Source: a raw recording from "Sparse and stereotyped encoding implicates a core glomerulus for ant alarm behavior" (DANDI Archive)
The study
The authors image odour-evoked calcium in the antennal lobe, the brain's first smell centre, of living clonal raider ants (Ooceraea biroi), and ask how alarm pheromones are represented across its glomeruli and how alike this is between individuals. Other recordings use other alarm pheromones, general odorants or paraffin oil (negative control).

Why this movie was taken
It is one of many recordings, in the unilateral alarm pheromone set, not chosen for what it shows. A worker 97-104 days into adulthood (ObirOrco-QF2, 15xQUAS-GCaMP6s, ie1-DsRed) received 48% 4-methyl-3-heptanone from 2.3 to 7.3 s. GCaMP6s in olfactory sensory neuron axons brightens as calcium rises. Right antennal lobe, up lateral, right anterior (the picture may be rotated or mirrored). Left: fluorescence, dim planes brightened. Right: rise over the first two volumes, largest among the planes, black 0% or less to white +150%; falls are not shown, and movement or depth drift can cause speckle, patches or bright edges. Two-photon maximum projection of 8 of 33 planes, 15 µm apart, 35-140 µm deep, so depth is lost; sideways movement corrected per plane, bleaching not corrected. 40 volumes, about 1.2 s apart, 0-47.18 s; 0.385 µm per pixel.

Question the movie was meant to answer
Does calcium in the sensory axons change around the odour pulse, and if so where, when and for how long?

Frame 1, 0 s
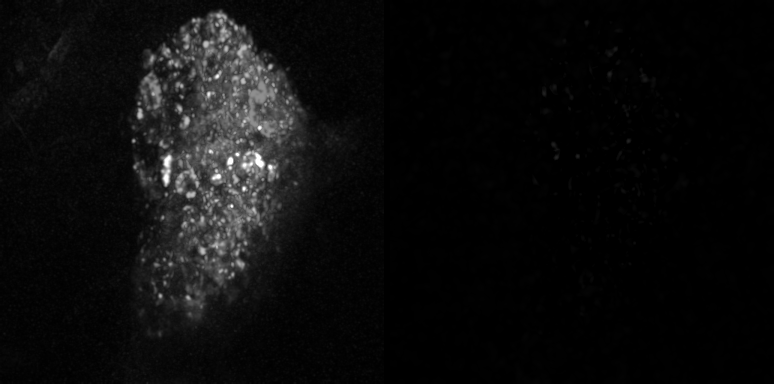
Olfactory sensory neurons of this ant run from the antenna into the antennal lobe, where axons whose neurons share a receptor generally converge on one glomerulus and synapse onto projection neurons and local interneurons. Clonal raider ants have roughly 500 glomeruli, matching an expanded odorant receptor family. The ObirOrco driver puts GCaMP6s in neurons carrying the co-receptor Orco, so the signal here is presynaptic and excludes the lobe's own neurons. When an odorant opens receptor-Orco channels in the antenna, spikes travel down the axons, calcium enters their terminals and GCaMP6s brightens. The coming pulse of 4-methyl-3-heptanone, an alarm pheromone, tests which glomeruli receive that input, and whether it is confined to a few or spread widely.

The axons are now in their pre-odour state. Their resting GCaMP6s already outlines the lobe, with uneven neuropil, several rounded or ring-like profiles that are probably glomeruli, and many very bright puncta, which could be axon swellings, dense terminals or accumulated indicator; resting brightness mixes expression level with calcium, so it does not mean activity. The rise map is nearly empty, with only faint specks and no filled glomerulus, as expected since this volume forms part of its own baseline.

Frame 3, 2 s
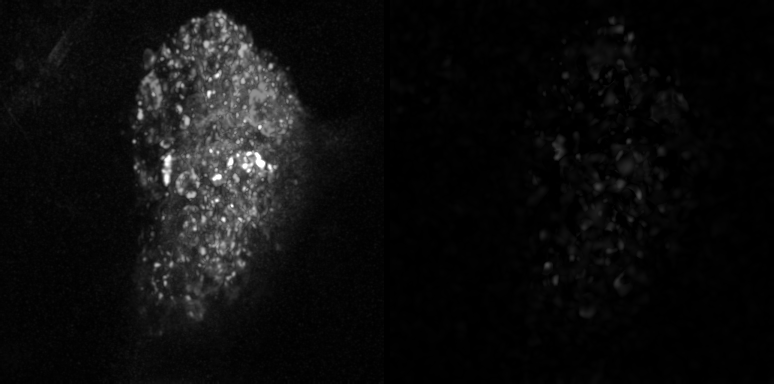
The sensory axons show no clear odour response yet. This is the third volume, beginning at about 2.4 s, so it was scanned just as the pulse opened. The vapour must still reach the antenna and open receptor-Orco channels, spikes must then reach the terminals, and GCaMP6s needs a few hundred milliseconds to brighten, so little or no signal is expected this early.

The rise map does go from nearly empty to weak, scattered patches along the whole lobe, including a few faint rounded ones that could be single glomeruli. None stands out, and the resting pattern of puncta and ring-like profiles is largely unchanged. Because this is the first volume outside its own baseline, and many patches are small crescents or specks beside bright puncta, slight tissue movement or depth drift probably explains most of them. Early calcium entry in a few terminals cannot be excluded; it should strengthen and fill the same glomeruli in the next volumes.

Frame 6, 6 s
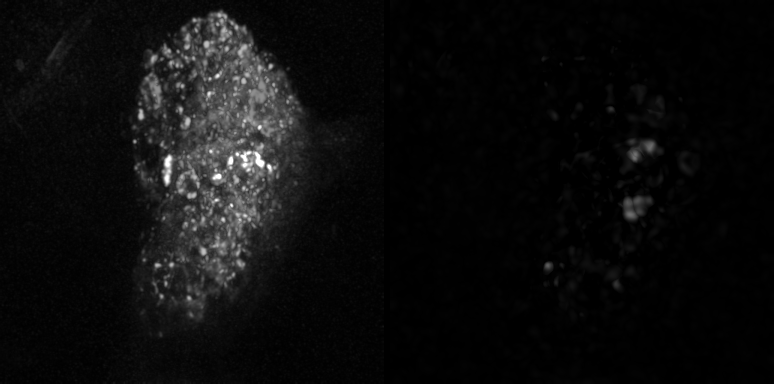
Two small groups of olfactory sensory axon terminals are now taking up calcium while the alarm pheromone is still flowing. A compact, lobed cluster in the anterior half, about midway between the lateral and medial ends, was only a faint patch one volume earlier and now fills smoothly, reaching about 60% at its brightest. Its rounded lobes, split by dark seams, are probably a few neighbouring glomeruli, though they could be parts of one. Spikes arriving from responding antennal neurons would open presynaptic calcium channels here. The rise comes about 3 s after the pulse began; other ants in this set show nearly the same lag, so vapour delivery probably accounts for most of it.

A second group just lateral to it is equally strong. Its lateral lobe fills together with the main cluster, and the same site responds in another trial of this ant, so this is probably odour input. Its medial lobe lies beside very bright puncta and had already brightened by about 4 s, out of a streak, so movement may contribute there. A faint ring-shaped rise also begins near the anterior edge.

Most earlier scattered patches have faded, supporting tissue movement over a widespread response. Most imaged terminals show no clear rise, so detectable input is local so far.

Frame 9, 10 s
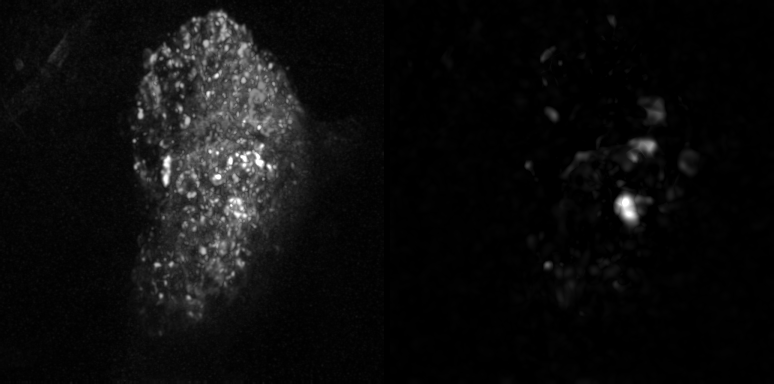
The strongest calcium response builds in axon terminals of the compact mid-lobe cluster and is still rising slowly after the odour valve closes. It climbs steeply through the volumes starting near 7 and 8 s, then more gently by 10 s, with its core at the +150% display limit, so clipping could hide further change. The same terminals now stand out in the fluorescence itself, which favours real calcium entry. The cluster's posterior part dominates while its anterior lobe stays weak, near 20 to 30%, probably because neighbouring glomeruli receive axons from differently tuned neurons.

The continued rise more than 2 s beyond the pulse probably reflects late-arriving or lingering vapour, though slow calcium clearance and slow GCaMP6s decay would help to hold the signal.

The more lateral group divides: its lateral lobe reaches about 70% by 8 s and holds, while its medial lobe beside the bright puncta already falls. Fainter patches appear farther lateral, near the anterior edge and at the posterior edge near the lateral end. All three rise at the same time in a second trial of this ant, so weakly driven glomeruli are likely, although tissue movement at odour onset could repeat too. Most terminals still show no clear rise.

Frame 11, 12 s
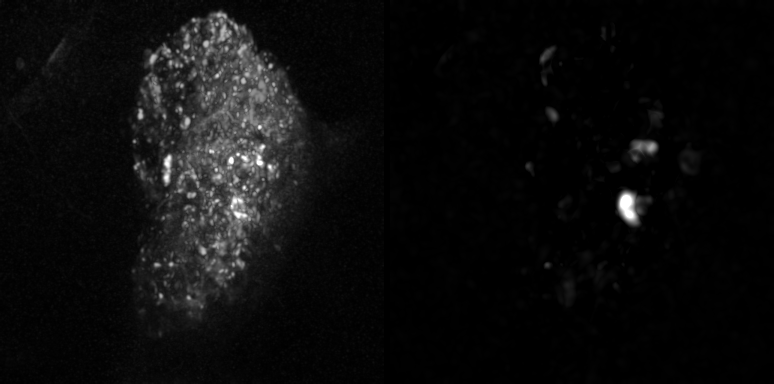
The main cluster's sensory axon terminals still hold high calcium nearly 5 s after the odour valve closed, and the rise has probably grown a little. The core at the display limit expands over these volumes, although the fluorescence itself has already levelled off, so any growth is small. Slow GCaMP6s decay alone should only let the signal fall. A real increase would mean that calcium is still being supplied, either because lingering vapour, or odorant held in the antennal sensilla, keeps the neurons firing, or because the terminals release calcium from internal stores; in fly olfactory axons, a 5 s odour recruits such a delayed store-dependent component (PMC3226658). The faint posterior flank shrinks as the core sharpens, however, so slight movement or depth drift may add to the apparent growth.

The cluster's anterior lobe stays weak, so the strong input has not spread into it. The lateral lobe of the neighbouring group persists near 70%. The farther-lateral and anterior-edge patches dim, as does a diffuse streak across the mid-lobe; for the two patches this probably means weak input ending early, while the streak could be movement. Clear, strong input therefore remains confined to very few terminals.

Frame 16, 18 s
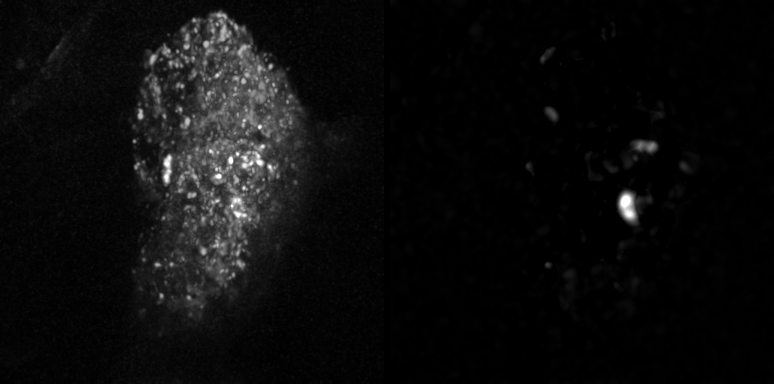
The strongly driven axon terminals hold high calcium until about 16 s, nearly 9 s after the odour valve closed, and then probably begin to recover. The near-limit core changes little at first, then shrinks at 17 and 18 s into two separate peaks, one lateral and one more medial. These could be two neighbouring glomeruli or two dense terminal zones within one. Such a long plateau outlasts what GCaMP6s decay alone would usually give, so lingering odorant, continued firing, calcium release from stores or slow clearance is probably involved. As drive weakens, pumps and exchangers would remove calcium faster than it is supplied. Clipping could have hidden an earlier, slower fall.

The lateral lobe of the neighbouring group fades by about a fifth, while the faint anterior-edge patch changes little. The weak patch at the posterior edge near the lateral end, which had kept growing until about 15 s, also begins to fade, so weak sites do not all keep one time course. New faint, irregular edges appear in mid-lobe as resting puncta and ring-like profiles change, so a depth shift may exaggerate the last step. No new glomerulus is clearly recruited, so sustained input stays local.

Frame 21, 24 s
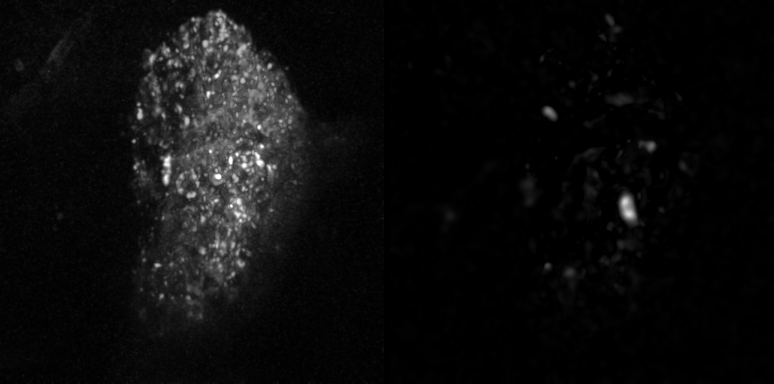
The strongly driven axon terminals are now clearing calcium, but slowly: nearly 17 s after the odour valve closed they still stand well above baseline. The cluster's core drops below the display limit step by step from 19 to 24 s, so this fall is easier to trust than the earlier plateau. Its lateral peak, the brighter at 18 s, fades faster and is now level with or below the medial one. Two neighbouring glomeruli losing drive at different rates could explain this, as could a small depth shift. Calcium removal is probably now outpacing a dwindling supply as odorant leaves the antenna.

The weak anterior lobe fades out by about 22 s, and the more lateral group shrinks and dims. A small patch toward the posterior-lateral side, present since the end of the pulse, instead brightens by about half, from roughly 40% to 64% at its brightest; a slow climb without a matching decay is probably drift. Faint specks also spread across the lobe and even beyond its posterior edge while resting puncta change, which fits tissue movement better than new sensory input.

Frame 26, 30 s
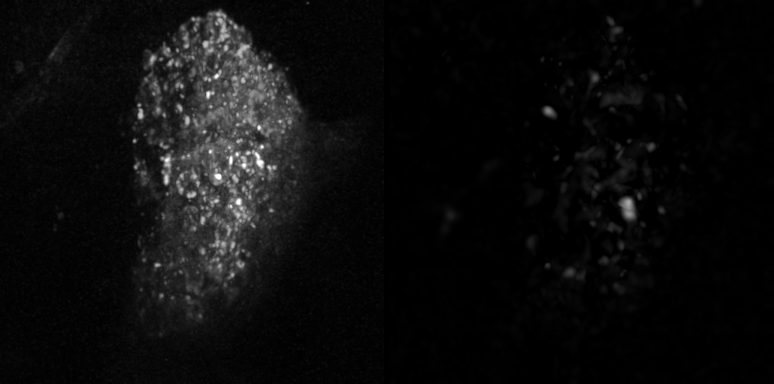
The main cluster's sensory axon terminals keep clearing calcium, but recovery is still incomplete about 23 s after the odour valve closed. The cluster dims and contracts, most clearly at its medial end, yet its core remains well above baseline. GCaMP6s would normally have decayed much further within a few seconds, so residual calcium or weak continued supply, perhaps from odorant leaving the antenna slowly, probably sustains it; a depth shift could also add a standing offset.

The lateral end regains the lead over the medial one from about 27 s, when a sharp seam also crosses the cluster. This weakens the earlier suggestion of two glomeruli recovering at different rates, because depth drift or a switch in which plane gives the largest rise could produce it.

The more lateral group keeps fading, whereas the posterior-lateral patch does not decay, again favouring drift. A diffuse patch emerges far lateral in the anterior half at about 24 to 25 s and then stays faint; with no new stimulus, it and the irregular patches multiplying through mid-lobe probably reflect movement rather than late recruitment.

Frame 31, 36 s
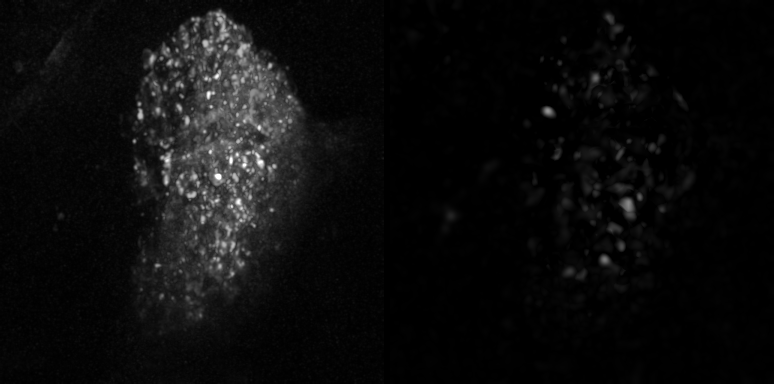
The main cluster's sensory axon terminals are closer to rest about 29 s after the odour valve closed, but calcium does not appear to fall smoothly. The mean rise drops from about 57% to 42% in one step between 30 and 31 s and then holds almost level. The medial part loses more than the lateral part, and the seam between them persists. Two terminal zones could recover differently, but a change in sampled depth could produce both the step and the uneven loss.

A small, separate patch medial to the cluster brightens abruptly at this same step and then holds. New odour-driven input is unlikely so late and with no new stimulus; a dense punctum shifting into a sampled plane explains this step better, although spontaneous firing cannot be excluded. Its coincidence with the cluster's drop makes a depth shift the likelier reading of both, so the true pace of calcium removal here is uncertain. The posterior-lateral patch also fails to decay and now rivals the cluster, so drift rather than odour increasingly sets the pattern. The cluster remains the clearest site with a rise, plateau and decay tied to the pulse.

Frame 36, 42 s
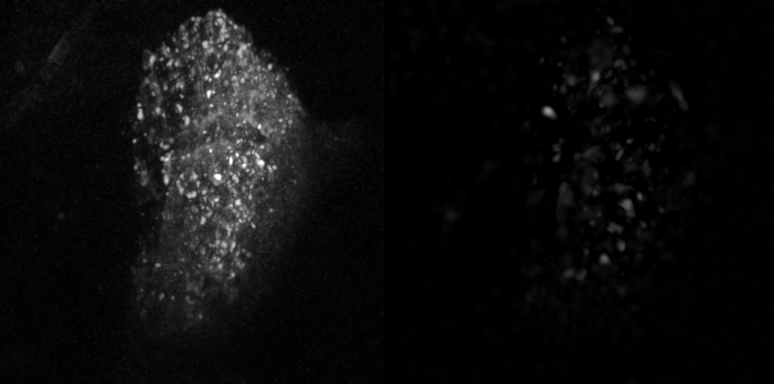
The main cluster's sensory axon terminals have nearly finished clearing calcium, about 35 s after the odour valve closed. The cluster barely changes until 38 s, then dims and narrows, its mean rise falling from about 43% to 23% and remaining mostly in its lateral part. This slow tail probably combines residual calcium or weak firing with an offset from drift. Bleaching could also lower it, but the posterior-lateral patch stays almost constant and is now brighter than the cluster, so uniform bleaching alone does not explain the fall.

The diffuse far-lateral patch in the anterior half, faint and irregular up to 40 s, takes on a rounded but still weak outline at 41 and 42 s. Its smooth outline could be a glomerulus with spontaneous firing, but with no new stimulus, and with other faint patches changing shape elsewhere in the lobe, a small depth shift is at least as likely. It is too weak and too late to count as an odour response.

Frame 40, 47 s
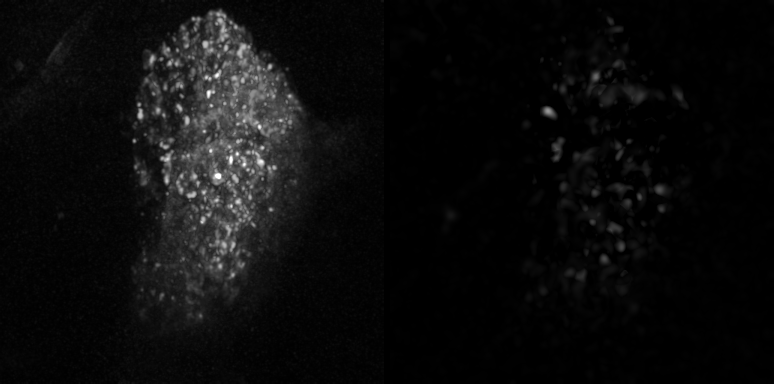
The main cluster's sensory axon terminals have returned close to rest about 40 s after the odour valve closed. The cluster's lateral part dims in two steps, near 44 and 46 s, to a small remnant of about 20%, no brighter than the drift-like specks around it, so full recovery cannot be separated from a residual offset.

The far-lateral patch does not strengthen: it loses its rounded outline and blurs into an irregular band with its neighbours, which weakens the idea of a spontaneously active glomerulus. Just anterior to the cluster, a compact spot appears abruptly between 44 and 45 s and then holds, while a posterior patch brightens at the same step. Simultaneous jumps at separate sites without a new stimulus fit a depth shift better than firing, and the posterior-lateral patch remains nearly constant.

This recording therefore supports one strong, delayed and long-lasting calcium response, perhaps in one to a few glomeruli, with a weaker neighbouring lateral site that also responds in another trial of this ant, and a few faint sites that are less certain.

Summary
In this ant's antennal lobe, Orco-expressing olfactory sensory axons carry odour input from the antenna, and presynaptic calcium brightens their GCaMP6s. Before the pulse the terminals showed only resting fluorescence. Scattered faint patches at 2 s were probably movement. By about 6 s, while 4-methyl-3-heptanone was still flowing, terminals in one compact mid-lobe cluster, probably one to a few glomeruli, were filling with calcium. They rose steeply at 7 to 8 s, more slowly to about 13 s, and stayed near the display limit until about 16 s, almost 9 s after the valve closed. Calcium then fell slowly from about 17 s, leaving a weak remnant by 47 s. A neighbouring lateral group responded at the same time: its lateral lobe reached about 70% by 8 s, held until about 15 s and then faded, while its medial lobe beside bright puncta rose and fell earlier and may include movement. A few fainter sites rose and faded around the pulse. Most other imaged terminals showed no clear rise. Late patches that jumped abruptly, or persisted without decay, fit depth drift better than new sensory input.

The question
Yes: calcium in the sensory axons rises around the pulse, in one compact cluster in the anterior half, midway between the lateral and medial ends, and in a weaker group just lateral to it. The rise is clear by about 6 s, near maximal from about 10 to 16 s, about half by 22 to 24 s, and near rest by 47 s. A second trial of this ant with the same odour repeats both sites, their timing and the fainter far-lateral and anterior-edge patches, so these are unlikely to be random drift. The sparse pattern fits older workers of this species, in which this pheromone drives a median of two responding regions (PMC11265976). The 6, 10 and 18 s frames show the main sites clearly; the 36 and 47 s frames show recovery mixed with drift. Exact onset, peak and end are uncertain because of volume timing, clipping and drift. Only 8 of 33 planes are shown and decreases are hidden. Without the oil control, odour specificity is unproven; in this same ant, 4-methyl-3-hexanol also drives the main cluster and, far more strongly, a site at the faint far-lateral patch.

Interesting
1. The main terminals hold high calcium long after the pulse, beyond what GCaMP6s decay usually explains. Vapour may linger, sensory neurons may keep firing, or the terminals may release stored calcium, as fly olfactory axons do with a 5 s odour (PMC3226658). I am fairly sure of the persistence, not of its cause. Other ants, and another odorant, give a similar lag and slow decay, so odour delivery or a general property of the terminals is likelier than something unique to this glomerulus. Measuring vapour with a photoionisation detector while recording antennal spikes, and testing lower concentrations, would separate these.

2. The cluster responds unevenly: its anterior lobe stays weak, and two peaks remain at 18 s. Its bright core is only about 12 by 6 µm. Adjacent glomeruli with different receptors could explain this, but so could zones within one glomerulus. Confidence is low, because the seam and the peak order changed with probable drift. Faster imaging of all planes, motion correction in depth and later glomerular staining would test it.

3. Many resting axons carry very bright puncta that show no clear odour response. They could be dense terminals, swellings or indicator aggregates, perhaps linked to age. The puncta are clear; their identity is a guess. Comparing young and old ants, with synaptic markers or electron microscopy, would help.

